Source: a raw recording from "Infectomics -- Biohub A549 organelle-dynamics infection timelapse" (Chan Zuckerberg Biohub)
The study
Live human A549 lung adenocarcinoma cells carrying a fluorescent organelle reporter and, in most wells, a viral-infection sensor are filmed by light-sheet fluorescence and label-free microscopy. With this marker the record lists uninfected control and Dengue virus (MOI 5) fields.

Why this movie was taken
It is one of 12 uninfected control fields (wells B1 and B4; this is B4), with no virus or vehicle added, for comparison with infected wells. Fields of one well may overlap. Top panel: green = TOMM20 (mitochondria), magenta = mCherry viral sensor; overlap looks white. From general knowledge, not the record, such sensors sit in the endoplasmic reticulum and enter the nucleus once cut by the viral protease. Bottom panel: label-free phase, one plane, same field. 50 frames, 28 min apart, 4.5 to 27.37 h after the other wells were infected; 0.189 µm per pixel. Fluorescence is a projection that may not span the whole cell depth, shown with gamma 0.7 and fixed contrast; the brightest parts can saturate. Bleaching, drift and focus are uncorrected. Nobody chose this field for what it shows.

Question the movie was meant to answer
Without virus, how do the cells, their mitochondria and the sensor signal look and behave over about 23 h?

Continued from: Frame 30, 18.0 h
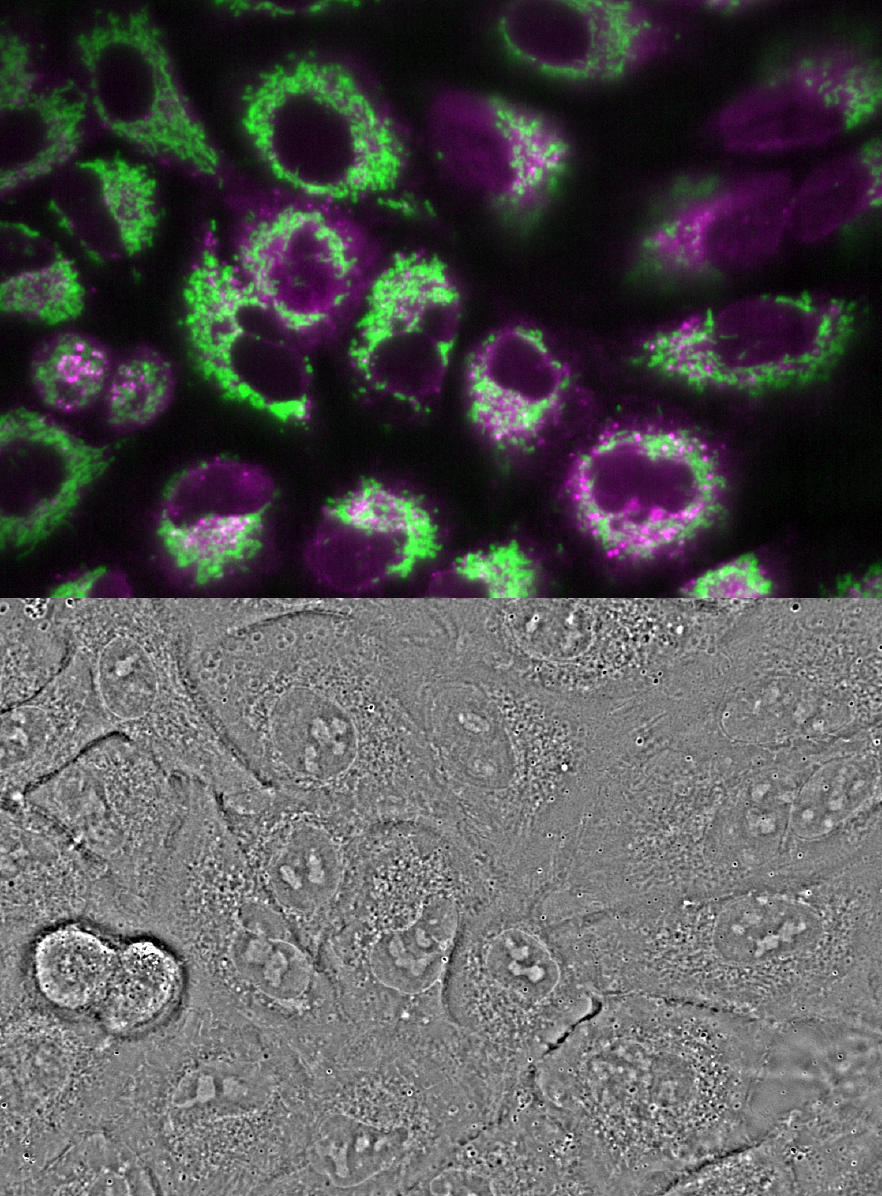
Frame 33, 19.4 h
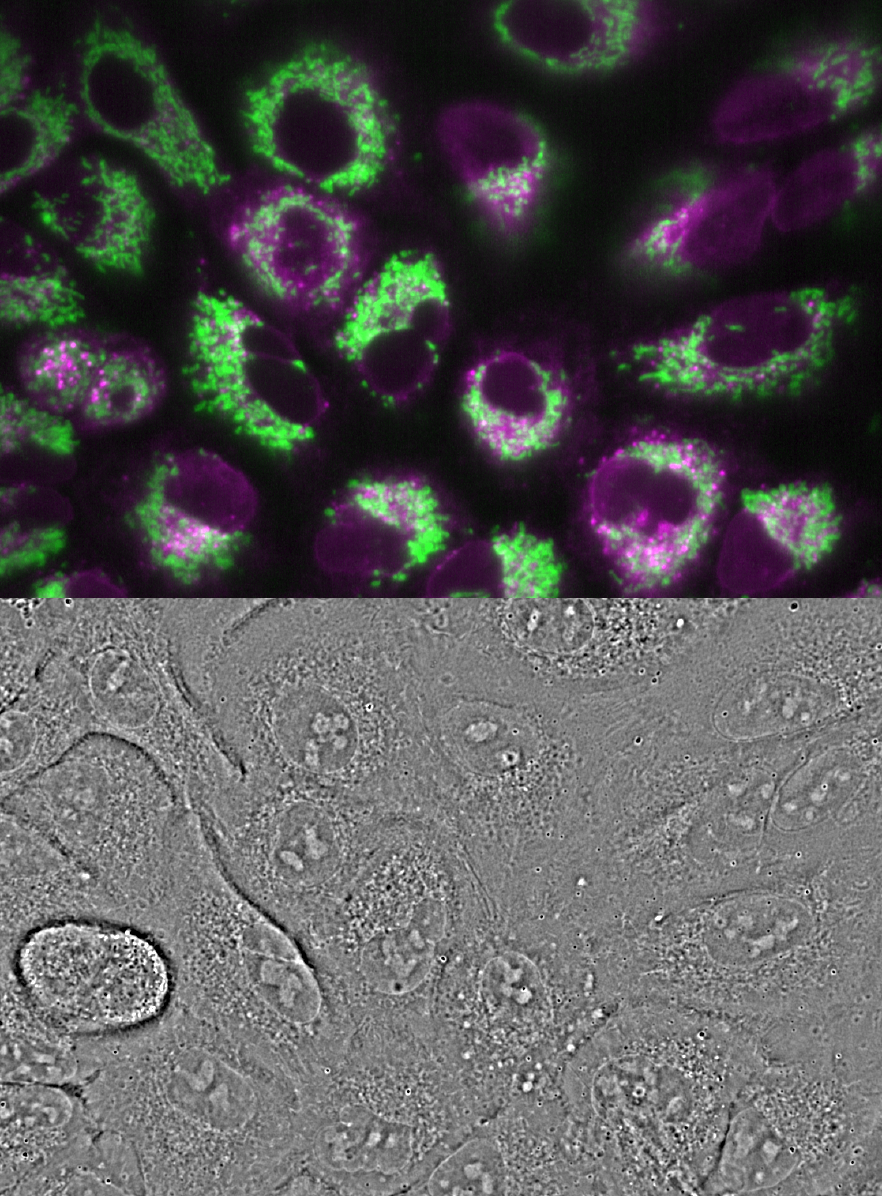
The sensor-rich pair at the left now looks like a failed cytokinesis. The cleft between the two rounded halves shallows by 18.5 h, when a faint line still crosses between them, and is gone by 19.0 h, leaving one smooth oval whose two mitochondrial clusters, each around a sensor-poor centre, lie close together. The furrow probably regressed before abscission, which would make a binucleate cell. Daughters pressed tightly together remain possible. In other cells, regression can follow trapped chromatin or a poorly anchored contractile ring; neither is visible here.

Just below, an edge cell divides normally: it is a sphere at 18.5 h and two flattening cells by 19.0 h, with mitochondria again on the sides away from the division plane.

The older binucleate cell loses its even ring. Its nuclei now lie off-centre, and mitochondria crowd the opposite side and below as a probable daughter of the lower-border division spreads into the adjacent gap. Contact may have reset its polarity. The cell behind it, in interphase with nucleus and nucleoli intact, bears marginal beads, probably blebs, from 19.0 h that have gone by 19.9 h. No nucleus fills brightly with sensor.

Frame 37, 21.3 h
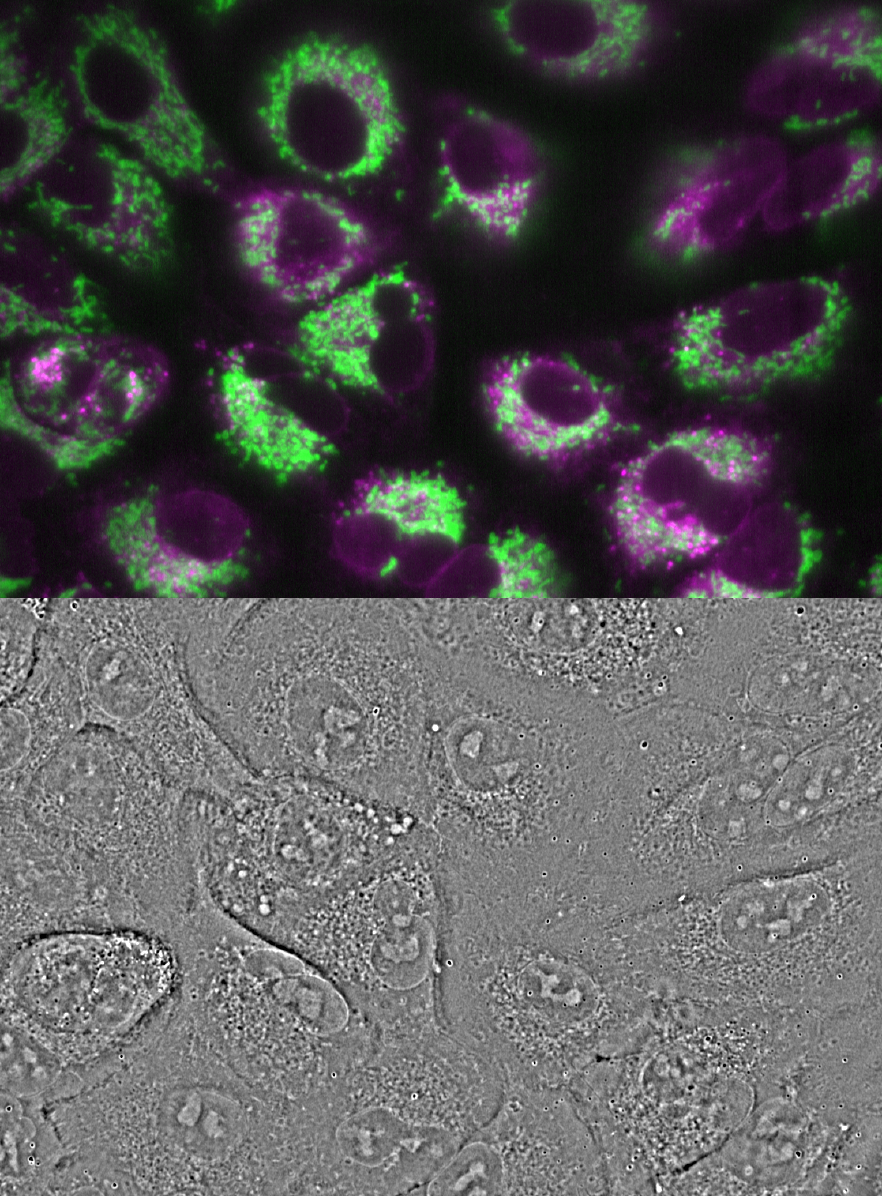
The sensor-rich cell that probably failed cytokinesis is respreading as one unit. It stays domed through 20.4 h, then its edge turns angular and flattens, about three hours after dividing; the normal divisions here respread within about an hour. Two mitochondrial and sensor clusters sit apart within one outline, and no furrow returns. This supports a binucleate product, though tightly pressed daughters are not excluded. A neighbour's mitochondria now extend beneath its lower margin.

The sensor-bearing cell nearer the centre pulls in. Dense beads line its margin at 20.4 h and have become fewer by 21.3 h, probably blebs or folded membrane from edge retraction, and its nucleus and mitochondria remain intact.

Just below it, a cell with a lobed or double nucleus swings its mitochondria from above the nucleus to beside it by 20.4 h, so nucleus and organelles probably turn together. Its similar neighbour compacts its long crescent. No cell rounds up anew, and no nucleus fills brightly with sensor.

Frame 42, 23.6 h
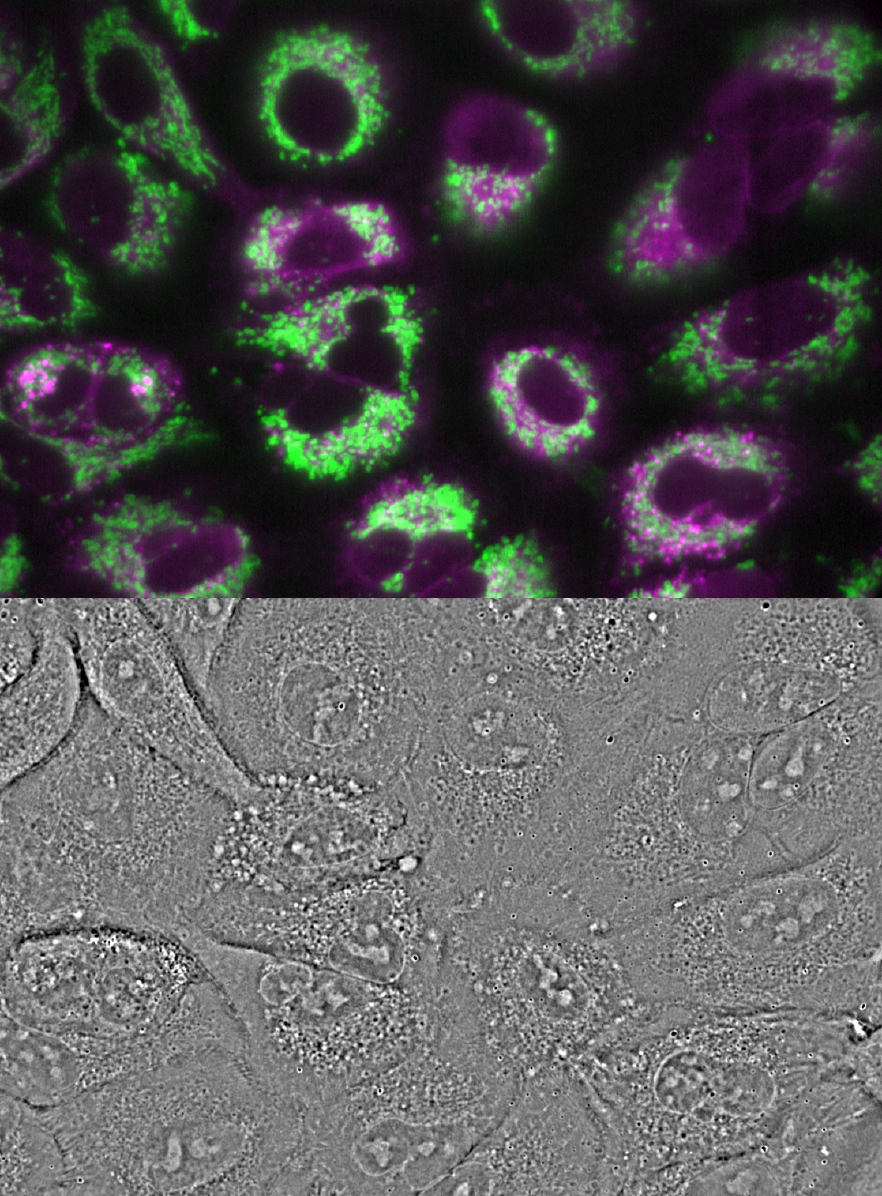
The two central cells with lobed or double nuclei reorganise without dividing. In the lower cell, the mitochondrial crescent swings from beside the nucleus to beneath it, in step with the nuclear lobes, supporting the idea that nucleus and organelles turn as a unit. By 23.2 h the nuclei of the two cells abut, with most mitochondria on their outer sides: daughter-like geometry without a fresh division, probably set by crowding or contact polarity, although these long-standing neighbours could be sisters from before filming.

The sensor-bearing cell above them narrows. Its mitochondria scatter into streaks by 22.2 h, then regroup around the nucleus by 23.2 h. Marginal beads persist, so their earlier thinning was not recovery; repeated retraction or mild stress could explain them.

The cell from the failed cytokinesis now shows two rounded nuclei, both darker in sensor than their cytoplasm. A continuous bridge of sensor-bearing cytoplasm joins the space between them, whereas a dark seam separates this cell from the neighbour beneath. This strengthens the binucleate reading. At the lower right, the early binucleate cell again has mitochondria almost encircling its paired nuclei as a neighbour draws away. No nucleus fills brightly with sensor.

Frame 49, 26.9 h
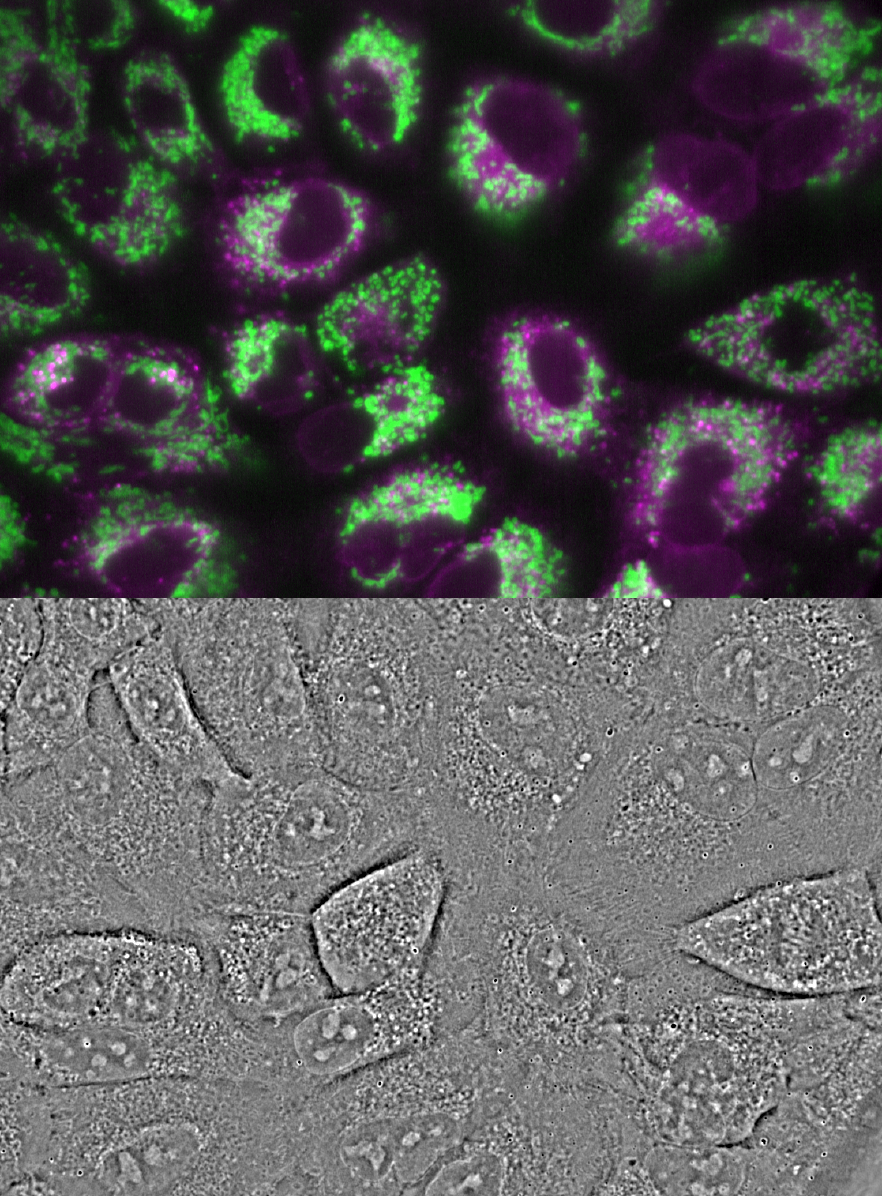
Mitosis returns as a burst of at least three completed divisions. The lower central cell, despite its lobed or double nucleus, is a sphere by 24.1 h with mitochondria scattered around a clear centre, two blebbing cells by 24.6 h, and flattening by 25.0 h. Such a nucleus therefore did not prevent division into two, probably on a bipolar spindle, though its chromosomes are not visible. The elongated upper-left cell divides over the same hour. Its ring-shaped neighbour is a sphere at 25.5 h with two parallel bands, probably separating chromosomes, inside a mitochondria-free centre, and is two cells by 26.0 h. The central daughters and those of the ring-shaped cell again gather mitochondria away from the division plane.

By 26.9 h a right-hand cell, without visible nucleoli since 26.4 h, has contracted around a plate-like band, probably metaphase chromosomes. The other lobed-nucleus cell is also angular with dispersed mitochondria and no clear nuclear outline: probable mitotic entry.

The sensor-bearing cell's marginal beads peak around 24.6–25.5 h and are gone by 26.4 h as it flattens, and another interphase cell is ringed by beads only near 26.0 h, favouring reversible blebbing over progressive injury. The putative failed-cytokinesis cell retains two nuclei in one outline. No nucleus fills brightly with sensor.

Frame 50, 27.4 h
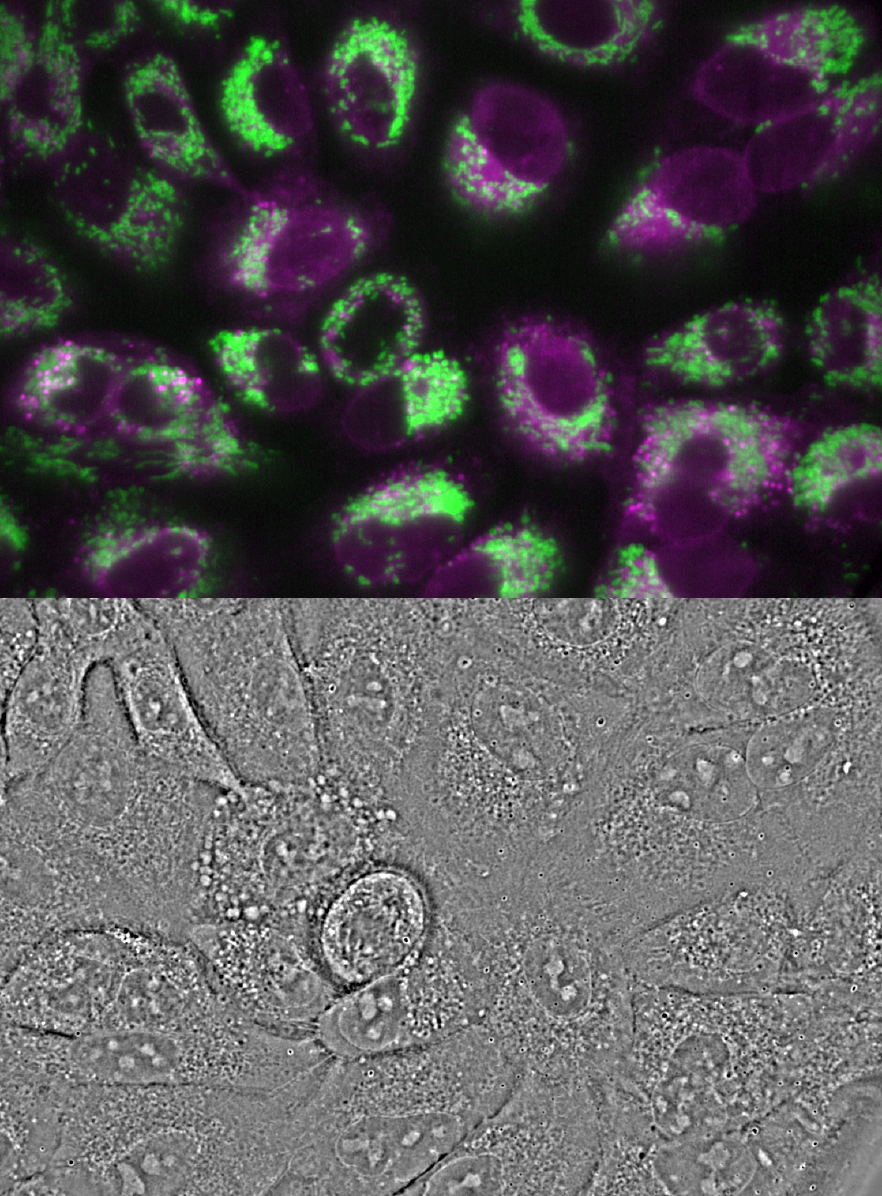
Both contracted cells from 26.9 h were in mitosis, at different stages. The right-hand one, which had shown a plate-like band, is now two flattening cells, each with mitochondria around its own sensor-dim centre; about half an hour from plate to flattening daughters matches the earlier divisions. The central lobed-nucleus cell has only now become a sphere. Its mitochondria, as separate short rods, form a shell around a clear interior where chromosomes and spindle probably exclude organelles; the movie ends before it divides.

The sensor-bearing cell above it blebs again: large beads ring its margin, its mitochondrial ring breaks into side clusters, and diffuse sensor overlies its nucleus, whose nucleoli persist. Flattening followed by renewed blebbing fits recurrent cortical contraction or retraction, as in other interphase cells here, though mild stress and pressure from the rounding neighbour remain possible and its fate is unresolved.

Nuclear sensor rises about 1.6-fold in that cell over the last interval, but also about 1.3-fold in a nearby interphase cell that is not blebbing, while TOMM20 dims across the field. A focus shift or overlying ER is therefore likelier than cleavage. Uninfected cells thus divide, migrate, bleb and rearrange mitochondria without strong nuclear sensor filling.

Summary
Uninfected A549 cells grew, divided and migrated until islands that left about a third of the field bare at 4.5 h became a nearly closed sheet by about 16 h. Mitochondria stayed crowded around nuclei but rearranged repeatedly: scattered rods in mitosis, one-sided clusters after many divisions, and rings or crescents in interphase, probably following microtubules. Divisions came at about 5.0, 5.9, 10.6, 12.9, 17.1 and 19.0 h, probably also at the border near 12.4 and 18.0 h, then in a burst from 24.1 to 27.4 h. Rounding took one or two frames, and most daughters were flattening within an hour. One sensor-rich cell furrowed by 17.6 h but lost its cleft by 19.0 h, and later showed two nuclei in one outline. The early binucleate cell led with its mitochondria into the gap (8–12 h), turned aside at a neighbour, and spread them into a ring by 16.2 h as space filled. Several interphase cells blebbed transiently, one of them from 20.4 h until about 26 h and again at 27.4 h. The mCherry sensor stayed mostly at nuclear rims, diffuse cytoplasm and puncta, with variable dim nuclear signal.

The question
The movie largely answers this for one field. It clearly shows a working baseline: mitosis with plate-like chromosome bands (5.4, 26.9 h), migration and gap closure (4.5 to 16.2 h), recurrent interphase blebbing, and mitochondria that reposition without an obvious, sustained collapse of the network. No nucleus fills strongly, as expected without protease, but several carry a modest diffuse signal, plain at 10.6 and 16.2 h and in more cells at 27.4 h, the last probably a focus effect. It exceeds nearby thin cytoplasm, so modest nuclear signal alone does not mean infection. In one Dengue field at the same display settings most nuclei fill by about 13 h, and four measured at 18 h were about two to five times brighter than the brightest of the few nuclei measured here. Strong filling is therefore distinguishable, while weak filling is not. Focus, projection depth and bleaching prevent firm claims about fine mitochondrial structure. One field cannot give population rates.

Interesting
1. Misshapen nuclei arise in two ways. Cytokinesis probably failed in one cell (17.6 to 27.4 h), leaving two nuclei joined by continuous sensor-bearing cytoplasm; yet both daughters of the completed 12.9 h division also re-formed lobed or multiple nuclei. I am fairly confident of both, although tightly pressed daughters are possible in the first. A lobed-nucleus cell later divided into two. Membrane and DNA labels would show whether the furrow regressed and how chromosomes were enclosed.

2. Mitochondria often gathered away from the division plane in new daughters. The sisters of the 10.6 h division separated, then met again by about 15 h with the same layout, and two lobed-nucleus cells adopted it at 23.2 h without a fresh division. Inherited centrosome position, contact polarity or crowding could set it. The pattern is clear, the cause a guess. Centrosome and microtubule labels, with cadherin or dynein inhibition, could separate these.

3. Dim sensor fills some nuclei to their outlines, clearly in daughters of the 10.6 and 12.9 h divisions. Mitotic trapping, reporter leak, host cleavage or ER above and below could explain it. Trapping alone does not: the nuclei of the cell that failed cytokinesis also re-formed after mitosis but stayed darker than their cytoplasm. I am confident of the signal but not its source. Confocal sections, immunoblots and a cleavage-resistant reporter would test this.

